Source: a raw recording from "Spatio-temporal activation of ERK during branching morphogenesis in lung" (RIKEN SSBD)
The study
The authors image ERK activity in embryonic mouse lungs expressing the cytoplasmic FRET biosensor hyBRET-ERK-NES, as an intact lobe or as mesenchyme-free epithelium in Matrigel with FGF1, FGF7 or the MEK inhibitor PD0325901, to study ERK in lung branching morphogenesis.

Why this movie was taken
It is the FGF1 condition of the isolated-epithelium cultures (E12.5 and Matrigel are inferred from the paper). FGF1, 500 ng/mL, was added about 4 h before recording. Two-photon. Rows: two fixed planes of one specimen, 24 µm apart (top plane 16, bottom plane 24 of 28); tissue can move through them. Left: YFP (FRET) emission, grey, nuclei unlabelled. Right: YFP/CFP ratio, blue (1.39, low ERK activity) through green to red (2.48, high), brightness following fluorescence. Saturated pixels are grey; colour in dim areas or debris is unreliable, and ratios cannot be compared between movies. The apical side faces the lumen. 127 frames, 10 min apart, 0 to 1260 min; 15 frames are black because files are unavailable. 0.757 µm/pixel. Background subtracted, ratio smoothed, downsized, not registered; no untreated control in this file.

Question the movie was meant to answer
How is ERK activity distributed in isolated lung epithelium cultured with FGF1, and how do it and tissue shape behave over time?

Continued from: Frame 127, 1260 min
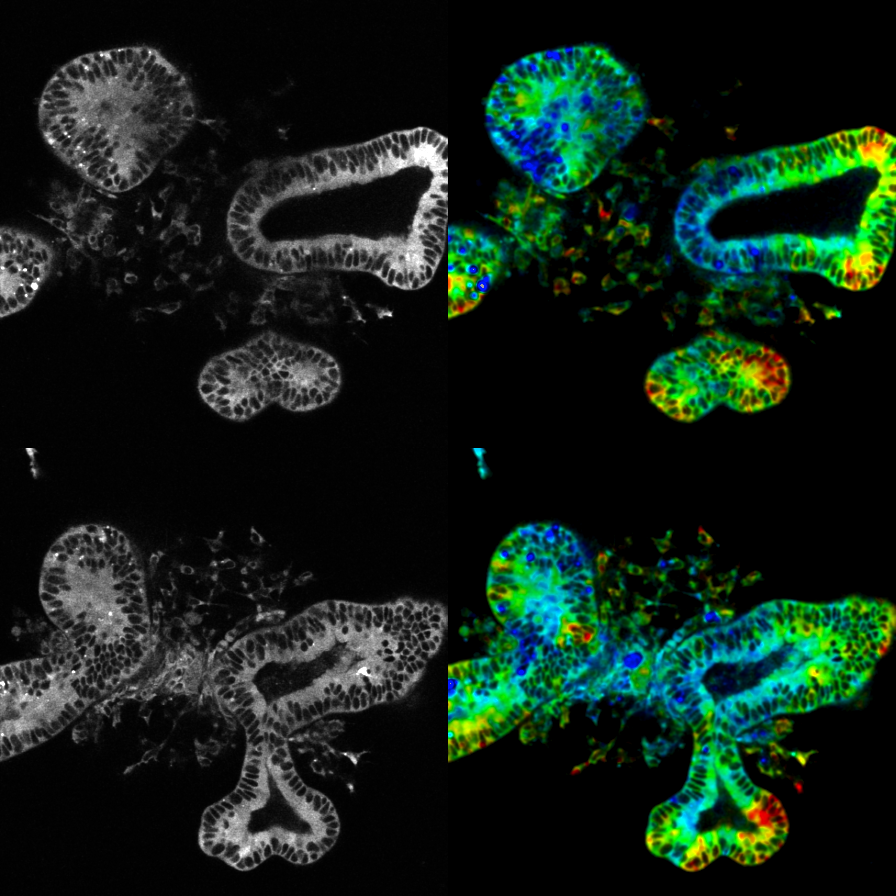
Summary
This isolated epithelium is a hollow, polarised sheet in which FGF1, acting through FGF receptors, Ras and MEK, can activate ERK. ERK activity was already high in the outward-bulging ends and low in the waist at 0 min. In the upper plane it rose in the waist to about 120 min, then eased by 230 min, while the cut end sealed. A small bud with an ERK-high tip lengthened by 370 min, showed a lumen by 440–510 min and joined the main cavity by about 620 min, then mainly widened. The waist-facing wall of its neck stayed ERK-active to about 860 min, then fell as the neck narrowed like a stalk. Its outer wall dented from about 1000 min and split into two daughter tips by 1260 min. Meanwhile the sealed end grew out with an ERK-high wall from 740–760 min, and the tall lobe became mostly ERK-low. The main lumens mostly shrank in section: the large lobe's upper lumen fell from about 6,500 to 3,900 µm² between 370 and 1250 min. Growth and folding of a thick wall therefore fit better than inflation, although drift through the fixed planes explains some apparent changes. The mesenchyme-free FGF7 culture in this dataset instead balloons into wide, thin-walled cavities.

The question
The movie answers this partly. ERK activity stays regional despite FGF1 in the medium: highest in the large lobe's outer cap and the growing bud, and low in the waist and adjoining flanks (0, 230, 670, 950 and 1260 min). The pattern also moves, rising at the sealed end and leaving the bud's neck. The tissue-wide ratio rises from about 1.94 to 2.10 by 210 min, then drifts down to 1.83; adaptation, dying cells or bleaching could contribute. High ERK generally accompanies convex, extending tips, as in FGF10-treated lung explants, where it correlates partly with curvature (PMC11364422). However, the inward-curving neck at 670 min was ERK-high, and the tall lobe stayed convex while mostly ERK-low (810, 950 min). Shape therefore does not fix ERK alone. Causality, FGF1 dependence and drift cannot be judged from one specimen without an untreated or inhibitor control.

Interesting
First, the bud's tip splits with no mesenchymal cells visible at the cleft. Two ERK-higher ends in the upper plane (from about 980 min) and a shallow dent in the deeper plane (from about 1000 min) appear together, well before the cleft deepens after 1110 min. The epithelium may position its own split, but ERK does not clearly come first. Registered 3D imaging and local optogenetic ERK activation could test this.

Second, spindly, probably mesenchymal cells lining both sides of the waist at 0 min become a dispersed population around it by 670–1260 min. They might help keep the waist ERK-low or narrow it. I am fairly sure they spread, but unsure of their identity or influence. Mesenchymal markers and stricter removal would test it.

Third, the sealed end extends although many cells there are probably dying, and some neighbours are ERK-high. In human colonic epithelium, apoptotic cells set off ERK waves in their neighbours (PMC9499537). This is a weak inference, since wound closure alone could explain it. Caspase staining, caspase inhibition and laser ablation could test it.

